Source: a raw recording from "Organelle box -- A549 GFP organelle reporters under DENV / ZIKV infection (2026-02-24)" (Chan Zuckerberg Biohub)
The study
Live A549 human lung adenocarcinoma cells, each well carrying one GFP-tagged organelle marker, were imaged in 3D every 6 hours on a spinning-disk confocal under four conditions: two uninfected replicate wells, Dengue virus and Zika virus. Filming began a few hours after virus was added to the infected wells; no dose is given.

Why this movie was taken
It is one of 17 uninfected control fields (wells A2 and B2) for this marker, to compare with Dengue (well C2) and Zika (well D2) fields; this one is from well B2. Left panel: GFP-tagged TOMM70, marking the mitochondrial outer membrane, as a maximum projection that may not span the cells' whole depth, shown with gamma 0.7 and fixed contrast; the brightest parts can saturate. Right panel: label-free phase of the same field, one plane. Scale 0.352 µm per pixel; fluorescence is reduced in size. There are only 4 frames, at 0, 6, 12 and 18 h after the first, so cells can move, divide or detach unseen between them. Bleaching, drift and focus are not corrected. Fields of one well may overlap and are not independent replicates. The field was not chosen for what it shows.

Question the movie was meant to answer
What do the mitochondrial marker and the cells look like without virus, and does anything change over 18 h?

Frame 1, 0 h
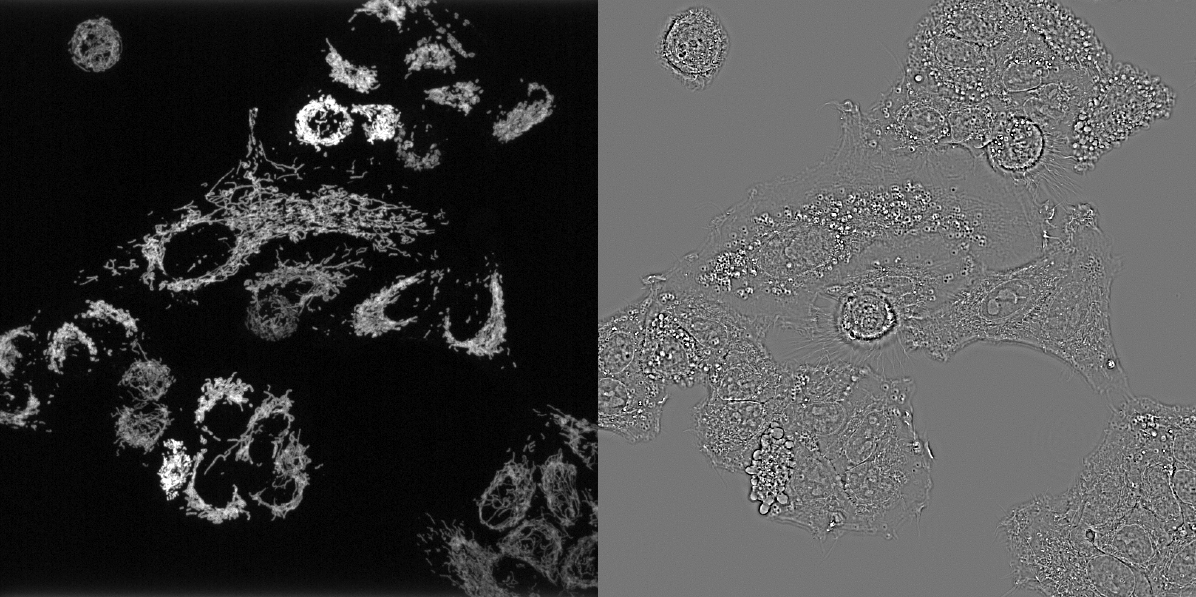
These A549 lung carcinoma cells carry TOMM70-GFP on the mitochondrial outer membrane. TOMM70 is an import receptor that takes hydrophobic precursor proteins, such as metabolite carriers, from Hsp70/Hsp90 chaperones. In other work it also helps relay MAVS antiviral signalling. Mitochondria constantly fuse, divide and travel along microtubules, so network shape reflects that balance, and flavivirus infection has been reported to shift it. This virus-free well tests how much the network, and the cells, vary over 18 h on their own.

At the start, most cells are spread and attached, in small islands with open space between them. Their mitochondria are mostly threadlike and gathered around dark nuclei. The largest cell holds a long, branched network that reaches into a narrow protrusion, while its cytoplasm is packed with granules, possibly lipid droplets, lysosomes or lamellar-type bodies. Neighbours in the upper island have shorter, denser mitochondria, and brightness differs widely, probably through marker expression, mitochondrial packing and cell height. Two rounded cells keep radiating retraction fibres, suggesting mitosis, though no chromosome marker confirms it; another round cell lies alone. In the lower island, a blistered, strongly granular cell with compact, bright mitochondria may be stressed or dying. Diverse mitochondrial shapes, and perhaps occasional stress, therefore exist without virus.

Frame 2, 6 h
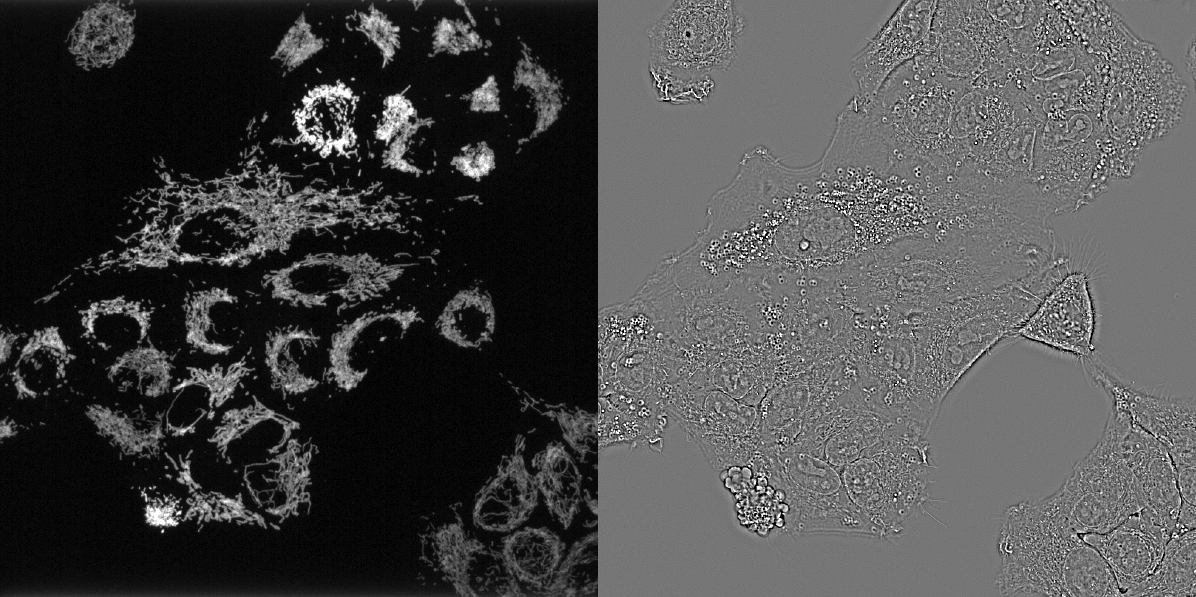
The cells have spread, moved and probably divided, raising cell cover from about 56% to 63% of the field while keeping largely threadlike mitochondria. Both rounded cells with retraction fibres are gone. At the upper island's site, two flat cells with compact, similarly bright networks now lie on either side of a straight border, as new daughters would. Beside the large cell, extra flat cells with matching crescent-shaped networks fill the space near the other site. This fits mitotic exit and respreading, although migration could also contribute and the divisions themselves went unseen. The lone round cell has flattened and pushed out a ruffled edge, so it was viable and perhaps still attaching.

The large cell keeps its long network and granules. The tip of its narrow protrusion stays in place, now against the upper island, while the thin lamella beside it has advanced about 14 µm, probably through actin-driven spreading; only scattered, mostly short mitochondria follow into it. At the island's right edge, a formerly spread cell appears to have contracted into a thick triangle with retraction fibres, its mitochondria now ringing the nucleus; it may be retracting or preparing to divide. The blistered cell is rounder, with clustered blebs and clumped, bright mitochondria, which strengthens the case for dying without virus.

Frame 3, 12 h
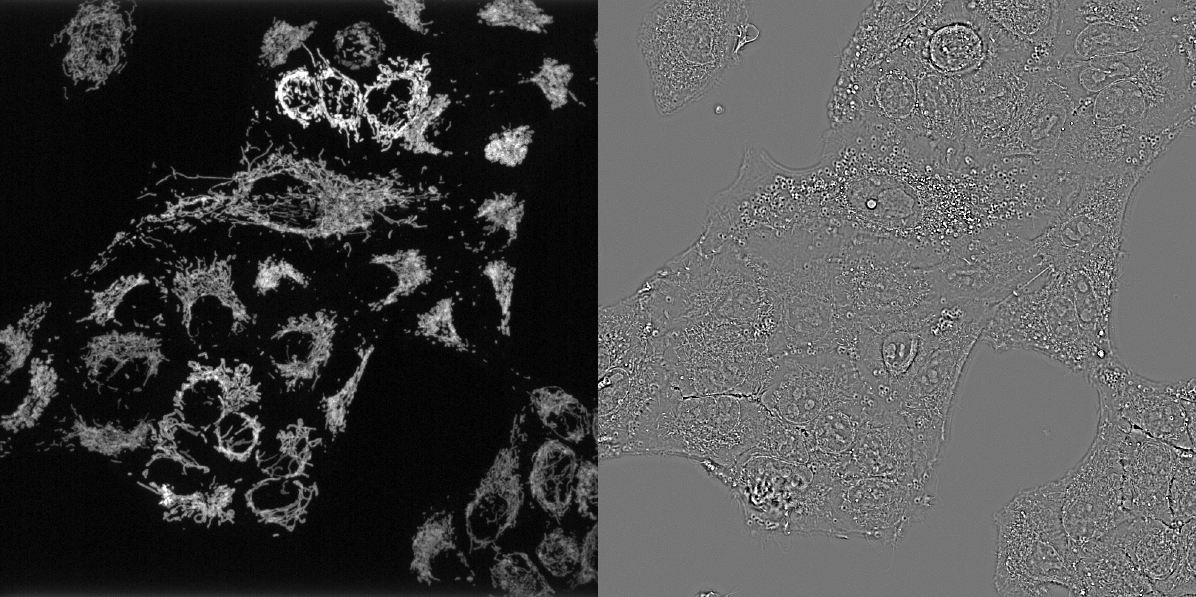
The population keeps growing and joining up without virus. In the upper island, the brightest ring-shaped cell of 6 h has probably divided: two smaller, similarly bright cells now lie side by side near its place and together hold about as much marker as it did, as expected if daughters inherit mitochondria. A bright neighbour has opened from a compact clump into a ring of longer tubules. Another cell there has rounded up, suggesting mitotic entry.

The contracted triangular cell has gone. Two flat cells now share a border there, with adjacent nuclei and compact, wedge-shaped networks on the far sides, and they restore a broad link to the lower-right island where the contraction had left thin strands. This favours division and respreading over lasting retraction. Just below the large cell, an oval network has likewise given way to two compact ones with similar total marker, probably another division; none was seen directly.

The large cell's nucleus has shifted about 25 µm toward the island's interior, and its mitochondria trail long tubules toward its old edge; cytoskeletal repositioning is likely. The blistered cell has collapsed into granular remains, and most of its bright mitochondrial clump is lost, supporting death, with neighbours perhaps covering or engulfing the debris. Elsewhere networks stay threadlike, with no shared shift toward fragmentation.

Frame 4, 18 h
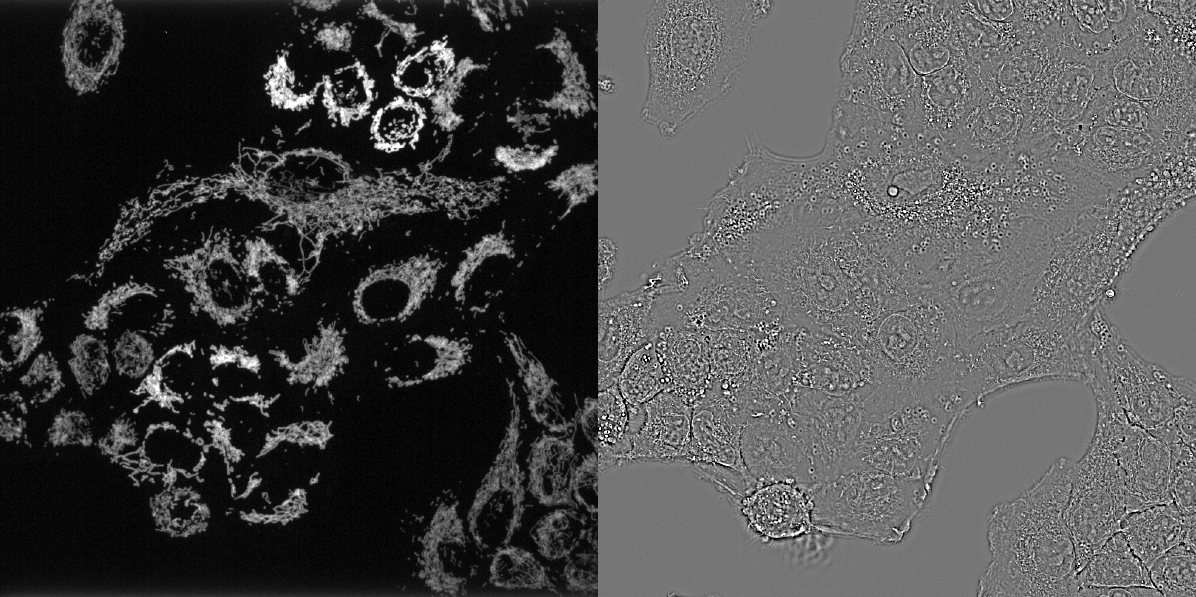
Without virus, the culture keeps dividing and closing its gaps; cells now cover about 75% of the field. The largest of the three bright upper cells has probably divided: two smaller, similarly bright mitochondrial rings now lie near its place, and the rounded cell above them is gone, consistent with mitotic exit. On the island's left side, two dim cells that have faced each other across a shared border since 0 h have both apparently become pairs of compact networks, each pair holding about as much marker as its predecessor. They may be sisters whose cell cycles stayed in step.

The bridge cells are flattening: their compact, wedge-shaped networks are replaced by wider crescents, and the crescent-shaped network of an inner neighbour now rings its broad nucleus. From the lower-right island, cells stretch long, aligned mitochondria into the bridge, which fills part of the bay.

The large cell stays well connected, packing mitochondria beside its nucleus and sending long tubules outward, probably along microtubules. At the debris site, the last of the bright clump is gone and a round, granular cell carries a dim network; it may be a rounded neighbour in mitosis, stressed or loaded with engulfed remains.

Over 18 h, mitochondrial layout varies with spreading and probable division, without population-wide fragmentation or collapse.

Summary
TOMM70 sits in the mitochondrial outer membrane and helps import precursor proteins, so its GFP tag outlines a network shaped by fusion, division and transport along microtubules. At 0 h, A549 cells formed sparse islands, two of them touching only through one cell's tapering process, with mostly threadlike mitochondria around their nuclei. Two rounded cells held retraction fibres, and one cell was already blistered, with compact, bright mitochondria. By 6 h the rounded cells had gone and flat cells with matching networks lay near their sites, consistent with division and respreading. The lone round cell had spread, and an edge cell had contracted. By 12 h a bright upper cell, the contracted cell and an oval cell had each probably become two, the link between islands was broad again, and the blistered cell had collapsed. By 18 h another bright cell and two dim neighbours had probably divided, bridge cells had broadened, and a round, granular cell occupied the debris site. The large granular cell kept a long network while moving its nucleus. Thus, spreading, crowding and probable division rearranged mitochondria without breaking up the population's networks.

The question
This movie answers partly. All four frames show what uninfected cells look like: mitochondria are mainly threadlike and perinuclear, but individual cells also have compact clumps, rings or long tubules, and marker brightness varies widely. Things do change. Cell cover rises from about 56% to 75% between 0 and 18 h, much as in three other control fields from the two wells, and one cell, already blistered at 0 h, apparently dies by 12 h. No shared fragmentation, collapse or marker loss appears: 83–86% of measured thread length stays in long connected pieces at every time, and typical mitochondrial brightness holds steady to within about 5%. That measure would miss subtle change inside dense clumps, and the brightest cells partly saturate. Four frames cannot show fusion, fission or the divisions themselves, and one field cannot set the control range. With no infected field here, the movie cannot show what either virus does.

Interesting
First, the large cell did not visibly divide in 18 h and kept long mitochondria, abundant granules and, from 6 h, a round refractile body over its nucleus. It could be senescent or polyploid; this is a weak guess. DNA content, p21, senescence-associated β-galactosidase and lipid or lysosome stains would test it.

Second, marker level seems to run in families: very bright cells appear to give bright pairs at 12 and 18 h, and two dim neighbours give dim pairs in the same interval. Marker level may be inherited through mitochondria and stable expression, and the dim pair may be sisters in step; colon cancer sister cells also share similar fates [PMC6299096]. I am moderately confident, because the divisions went unseen. Frequent imaging with lineage tracking would test this, and would show whether high TOMM70 alters mitochondrial shape or antiviral signalling.

Third, cells along the bay between islands hold smooth, concave edges in all four frames, not only once the bridge is broad. Cultured epithelia tend to use purse-string contraction at concave edges [PMC12527913], so a contractile actin cable may help close the gap, but tension between fixed attachment points could give the same shape; I have low confidence. Imaging actin and myosin II, then cutting the edge by laser or inhibiting myosin, would test this.

